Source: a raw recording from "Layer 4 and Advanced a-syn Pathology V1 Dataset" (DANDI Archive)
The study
Alpha-synuclein preformed fibrils, which seed Lewy-like aggregates, were injected into mouse primary visual cortex (V1), and neuronal calcium was imaged there in living mice months later. Thy1-jRGECO1a mice were used for the advanced stage (11-13 months).

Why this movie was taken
It is one of many runs collected to follow V1 activity. It shows live mouse 1229, 13 months after injection; the file does not say whether it got fibrils or was a control. The run is labelled DG, read as drifting gratings; stimulus times are not stored. Two-photon imaging of jRGECO1a, a red calcium indicator in excitatory neurons, brighter when they fire; it does not label aggregates. Left: fluorescence, fixed contrast. Right: same field, rise above each pixel's 30th percentile in this clip, black 0% to white +23%, extra smoothing, dim pixels damped; fine speckle is noise, embossed edges are tissue motion. The clip is 150 frames over 59.6 s, 0.4 s apart, from raw frames 496-1095 of 1500 (10 Hz), four averaged per frame, then smoothed over neighbouring frames, so brief events are blurred. Frames were rigidly aligned (up to 5 px); bleaching was not corrected. Scale not recorded; the view may be rotated or mirrored. Not chosen for content; it may be uneventful.

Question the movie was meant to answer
What calcium activity, if any, do excitatory neurons in this V1 field show during a visual stimulation run, and where and when?

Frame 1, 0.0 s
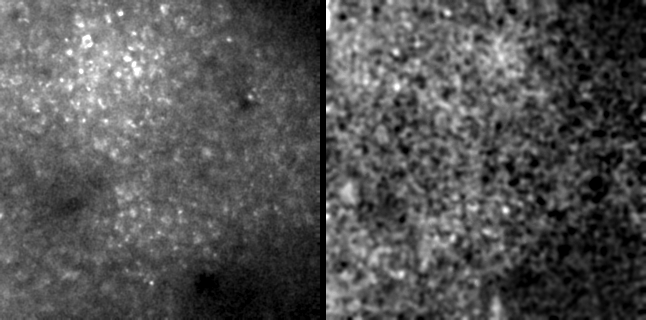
Excitatory neurons of primary visual cortex are being read out here through jRGECO1a, which brightens when spikes open voltage-gated calcium channels and calcium binds the sensor. In healthy mouse V1, a drifting grating drives neurons tuned to its orientation and direction; in young Thy1-jRGECO1a mice about half the cells respond to some grating (PMC6181368), though fewer at any one direction. Fibril-seeded alpha-synuclein aggregates could disturb this by altering synapses or excitability, but this mouse's treatment is unknown and aggregates are unlabelled.

At the start, the tissue shows a hazy glow, probably neuropil and out-of-focus cells, with few clearly outlined cell bodies. Dark patches are probably blood vessels or their shadows, which lack indicator. The small bright grains, densest in one region and in places ringed around a darker centre, are not in themselves evidence of firing: in other work, jRGECO1a accumulates in lysosomes (PMC4846379), and aged neurons also carry autofluorescent lipofuscin.

Against the clip's own baseline, most of the field shows speckle on a broad elevation, which could partly reflect later bleaching. Two compact patches stand out: a possibly soma-sized one near the side edge, about 10% above its surroundings, and a small one at the lower edge beside a dark vessel-like area, about 14% above. A fainter diffuse area lies among the neuropil. Any of these may be active, but one frame cannot establish a transient.

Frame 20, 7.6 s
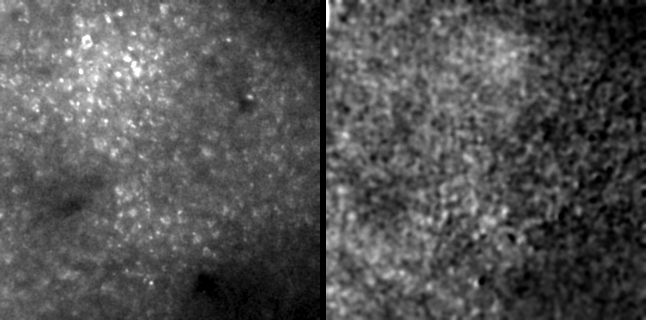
The cortex brightens broadly before any single neuron does anything convincing: the whole field rises by a little over 2% between 0.8 and 3.2 s, with smaller peaks at 5.2 and 7.2 s. Summed calcium in dendrites and axons could do this, as neuropil follows gratings more reliably than cell bodies in other work (PMC5519560). A focus shift or stray light could also lift every region together, and no cell body leads the rise.

Two small sources behave differently. The compact patch near the side edge is gone by 1.2 s. That fits the tail of a brief calcium transient, since jRGECO1a signals fall by half within a few tenths of a second after visual responses in other work (PMC6181368, PMC4846379), but its onset preceded the clip, so noise remains possible. The patch at the lower edge, beside the dark vessel-like area, holds near 15% above its surroundings until about 3 s, fades by 5.6–6.0 s, and returns faintly at 6.8–7.6 s. If neuronal, it implies sustained firing or slow calcium clearance, though motion at the edge could mimic it.

The diffuse rise in the neuropil beyond the grain-rich region persists throughout, so it marks no discrete response. The streaks around 4–5 s and embossed texture afterward probably reflect slight brain movement, not active dendrites.

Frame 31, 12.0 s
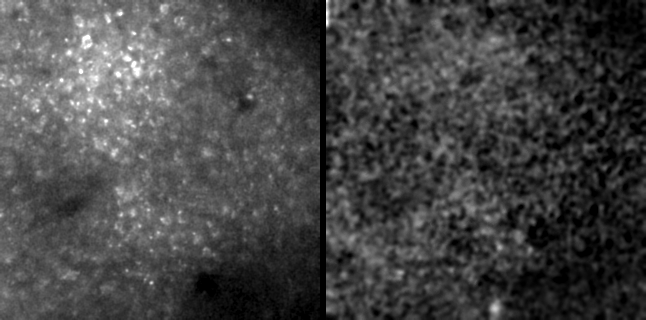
A small group of processes or a single neuron at the lower edge, beside the dark vessel-like area, may be active again. Its compact calcium signal is near baseline at 8.8–9.6 s, faint at 10.4 s and about 15% above its surroundings from 11.2 to 12.0 s, in about the same place as the earlier lower-edge patch. Recurrence at one site makes random noise less likely and would fit an excitatory neuron firing in bouts, its calcium building over more than a second. Whether a grating drives it is unknown.

Motion remains a rival explanation: the patch was missing while embossed texture marked displaced tissue, and returned as that texture faded, so a source at the border could simply have shifted back into view or focus. No outlined soma brightens there in raw fluorescence.

The field as a whole dims by about 3% between 7.2 and 9.2 s, one of its largest drops, then rises briefly by more than 1% at 11.2 s. With the earlier peaks at 3.2 and 7.2 s, that makes three field-wide rises spaced 4 s apart, which could be an early sign of a repeating stimulus. Neuropil input, screen light reaching the detector or small focus shifts could each lift every region together. No other cell shows a convincing response.

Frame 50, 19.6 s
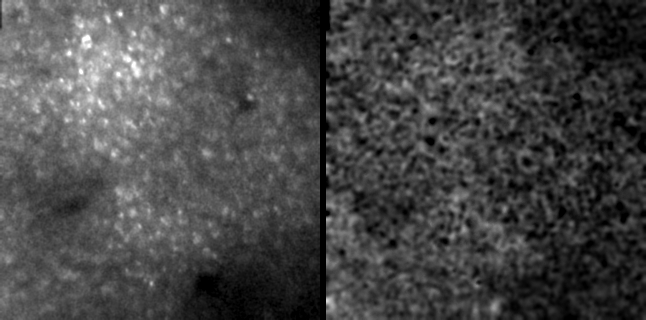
The lower-edge source stays active far longer than one burst would allow. Its calcium signal holds at 15–19% above its surroundings until about 15 s, then eases to roughly 10% at 16.4–18.4 s and is still there at 19.2–19.6 s. A single short burst would leave jRGECO1a within about a second, so a neuron or cluster of processes there probably kept firing at a declining rate, or cleared calcium slowly. The signal is equally strong while the surrounding grains are sharp at 11–12 s and blurred near 14–15 s, so it does not simply follow focus or motion, although its place at the border keeps some doubt.

The whole field brightens together again at 15.2 s and, by about 2.5%, at 19.2 s, continuing the 4-s spacing of the peaks at 3.2, 7.2 and 11.2 s. Such regularity suggests something paced by the stimulus: either brief input to the neuropil or screen light reaching the detector. A smaller rise at 12.8–13.2 s falls off this beat, and its bright grains beside dark spots point to displaced tissue.

No other soma shows a sustained transient, so any grating-driven firing of individual neurons is sparse or below detection.

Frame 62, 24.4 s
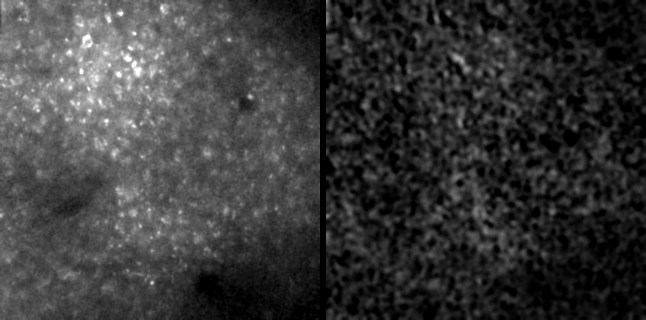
The neuropil, the mesh of dendrites and axons between cell bodies, shows two weak, broad rises, while no individual neuron stands out. The first peaks at 20.4–21.2 s and falls by about 2% to 22.0 s. It lifts each region roughly in proportion to its fluorescence, as a shared calcium rise would, for example from visual input or a change in arousal. A focus shift or laser fluctuation would look alike: the grains are blurred as the rise begins and sharper as it fades, so tissue from another depth may have entered the plane.

The second peaks at 23.2 s and is gone by 24.4 s. It is the next in the series of field-wide rises at 4-s intervals that began at 3.2 s, so a repeating visual stimulus, or its light, is the likeliest pacemaker.

The lower-edge source fades through 20.4–21.2 s and reaches baseline by about 22 s, ending an episode of some 11 s. It did not follow the rise at 23.2 s.

The short bright streak with a dark flank among the upper grains at 24.4 s looks like displacement, not a firing dendrite.

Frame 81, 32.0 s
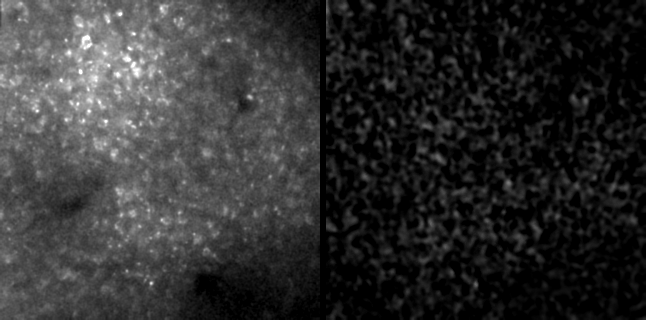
The field keeps pulsing weakly in step while individual neurons stay quiet. Broad rises of about 1% peak at 27.2 s and near 31 s, each gone within about 2 s and each 4 s after the last, on a slowly falling baseline. This regularity suits a repeated visual stimulus better than random arousal or drift. The signal may be brief neuropil calcium or screen light reaching the detector; with no neuron standing out, the rise alone does not separate them.

The lower-edge source, silent since about 22 s, reappears faintly at 27.6–28.0 s, roughly 5% above its surroundings, and is gone by 28.8 s. It is much weaker and shorter than its earlier bout and close to the noise, so a brief burst of firing is possible but not secure.

The streak among the upper grains is gone by 25.6 s, as expected if it came from displacement. Small bright specks at 30.8 and 32.0 s do not persist at one site, so I would not call them transients. The lack of clear single-cell responses could reflect sparse firing, weak drive or low sensitivity, and cannot be attributed to alpha-synuclein pathology.

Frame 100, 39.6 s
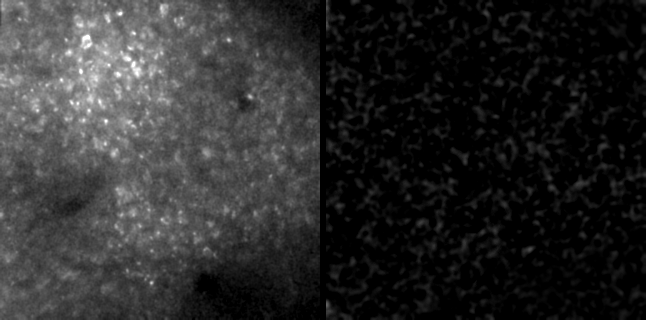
The excitatory neurons remain quiet individually: no cell body or process holds a calcium rise, and the lower-edge source stays near its baseline. The shared rhythm continues, with field-wide rises of about 1% or less peaking at 35.2 s and near 39 s. They arrive on the same 4-s schedule as before, so the visual stimulus, through neuropil input or its own light, still looks like the pacemaker. The lower-edge source does not follow that schedule.

Beneath the pulses the signal sinks across most of the field, reaching its lowest level of this interval at 39.6 s. The grains dim along with the tissue around them, so the fall is not confined to neuropil that can change its calcium. That favours bleaching or a slow focus shift over a loss of background input, and agrees with the grains being deposits that report little activity.

The faint patches near the larger dark vessel-like area at 37.2 and 38.4 s differ in position and are gone by 39.6 s, so noise or slight tissue movement explains them better than firing. The bright border strip at 36.0 s is an alignment edge.

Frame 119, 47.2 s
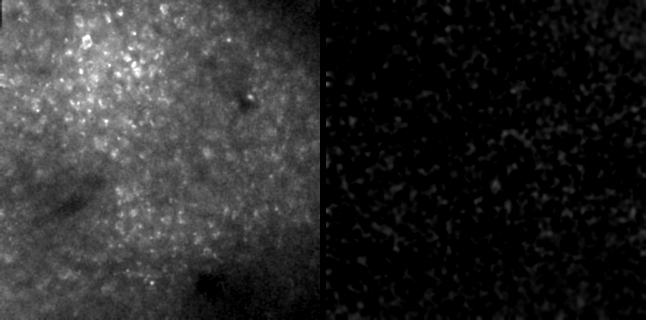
The excitatory neurons still show no convincing individual response: no cell body or process holds a calcium rise, and the lower-edge source stays silent.

The shared change is a weak, field-wide rise of about 1.5% at 43.2 s, already gone by 44.8 s, followed by a slightly smaller one at 47.2 s. Both fall on the 4-s schedule kept since the start, which argues against chance flicker or spontaneous arousal and for something tied to the visual stimulus. A volley of input reaching many dendrites and axons could raise neuropil calcium this way, and the time course would suit jRGECO1a. But the rise is nearly uniform, with no neuron standing out. The larger dark vessel-like area gains no less, for its brightness, than the neuropil around it, whereas indicator-poor tissue should contribute little. Light from the stimulus screen reaching the detector is therefore at least as likely.

Between the pulses, the signal sinks to its lowest point near 46.0 s, below the level at 39.6 s, consistent with drift or gradual bleaching. Small specks at 42.0 and 47.2 s occupy different sites, so they are probably noise.

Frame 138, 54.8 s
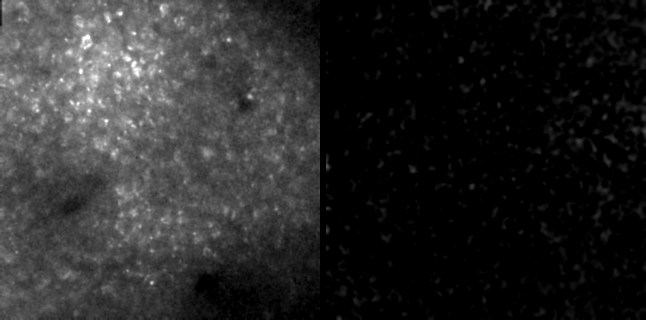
The excitatory neurons remain quiet individually: no cell body or process holds a calcium rise, and the lower-edge source stays silent. The shared signal sinks again by 48.4 s, shows a small off-beat bump near 49.2 s, then rises by about 2% across the field at 51.2 s and is mostly gone by 52.4 s.

The rise at 51.2 s comes 4 s after the one at 47.2 s and 8 s after the one at 43.2 s, so it is the thirteenth in a regular series. A recurring visual stimulus is the natural pacemaker, since arousal and focus drift would not keep such time. What carries the signal is less certain: brief calcium entry into many dendrites and axons, or stimulus light leaking into the detector. The rise is nearly uniform and no neuron stands out, which leans toward leaked light.

A compact speck at 52.4 s is not sustained at 53.6 s, so it is probably noise. The faint elevation at 54.8 s on the side away from the grain-rich region is too weak to call a local response.

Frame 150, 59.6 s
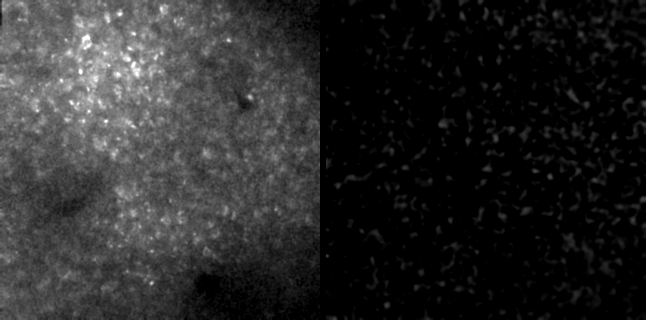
The excitatory neurons end the clip without a convincing individual response: no cell body or process holds a calcium rise, and the lower-edge source remains silent. The shared signal rises weakly across the field at 55.2–55.6 s, is gone by 56.4 s, and rises again near 59 s.

These complete a series of fifteen field-wide rises at 4-s intervals. The same 4-s period appears in other grating runs of this dataset, but not in the one spontaneous run compared, from another mouse, so it is probably the stimulus cycle. In one of those runs (mouse 1165), the rises are larger where the tissue is brighter, as expected of calcium. Here they add about the same amount to dark vessel-like areas, neuropil and grains, which points to screen light reaching the detector, with diffuse, out-of-focus neuropil activity still possible.

The compact patches at 58.8 s do not persist. The wider speckle at 59.6 s accompanies grainier fluorescence, so noise explains it better than firing.

Over the minute, the lower-edge bout at about 10–21 s remains the best candidate for local activity. It lasts through several cycles without following them, and without stimulus times or aggregate labelling it cannot be tied to gratings or alpha-synuclein pathology.

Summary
In primary visual cortex, excitatory neurons integrate visual and internal inputs. When they spike, calcium enters and jRGECO1a brightens. In other work, gratings activate neurons tuned to their orientation, and neuropil responds more reliably than cell bodies (PMC5519560).

Here individual neurons stayed mostly quiet for a minute, but the whole field pulsed weakly. Rises of about 1–2.5%, each lasting about a second, peaked every 4 s from 3.2 to about 59 s, fifteen in all. A few smaller peaks fell between them, and a broad rise at 20–21 s was off this beat. A compact, possibly soma-sized patch near the side edge faded by 1.2 s. A small source at the lower edge, beside a dark vessel-like area, was raised from the start until about 5 s. It reappeared at 10.4 s, held at 15–19% above its surroundings until about 15 s, eased to about 10% at 16–20 s and ended by 22 s, with faint returns at 6.8–8.4 and 27.6–28.0 s. This would fit a neuron or a few processes firing in bouts, but its border position leaves doubt. Beneath the pulses, the field dimmed by about 11% after 3 s and levelled off after about 45 s. The grains dimmed by a similar fraction, which favours bleaching or slow focus drift over falling activity.

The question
The movie answers this partly. The field-wide 4-s rhythm is probably stimulus-paced: other grating runs of the dataset share the period, and the one spontaneous run compared, from another mouse, lacks it. Whether it is calcium is doubtful. It adds about the same signal to dark vessel-like areas, neuropil and bright grains, as light from the screen would, whereas in mouse 1165 the pulses grow with tissue brightness. The best candidate for local calcium activity is the lower-edge source, at 0–5 s and 10–21 s, which does not follow the rhythm. The side-edge patch at 0 s is weaker evidence, because its onset was missed. No convincing transient in an outlined soma appears, although the same search finds many in mouse 1165 and in this mouse at 11 months. Sparse or brief firing may have escaped detection, and unknown treatment prevents any conclusion about alpha-synuclein.

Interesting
1. The 4-s pulses could be screen light reaching the detector or diffuse neuropil calcium evoked by each stimulus. I am confident of the rhythm, fairly confident that the stimulus paces it, and lean toward leaked light. Recording with the laser shuttered while the screen runs, and logging stimulus times, would separate these.

2. The lower-edge source has two main episodes lasting seconds, longer than jRGECO1a usually reports after a short burst. Repeated spiking, or slow calcium clearance in a stressed neuron, could explain this. Confidence is low to moderate, as the source sits at the border. Centring it and imaging faster across several depths would test this.

3. Bright grains cluster in places around darker centres. They could be jRGECO1a in lysosomes, where it gathers in these mice (PMC6181368), or lipofuscin around nuclei, reflecting age or strained protein clearance. I am fairly confident they are not firing, but unsure what they are. Emission spectra, indicator-negative littermates and LAMP1 or phospho-synuclein staining would distinguish these.

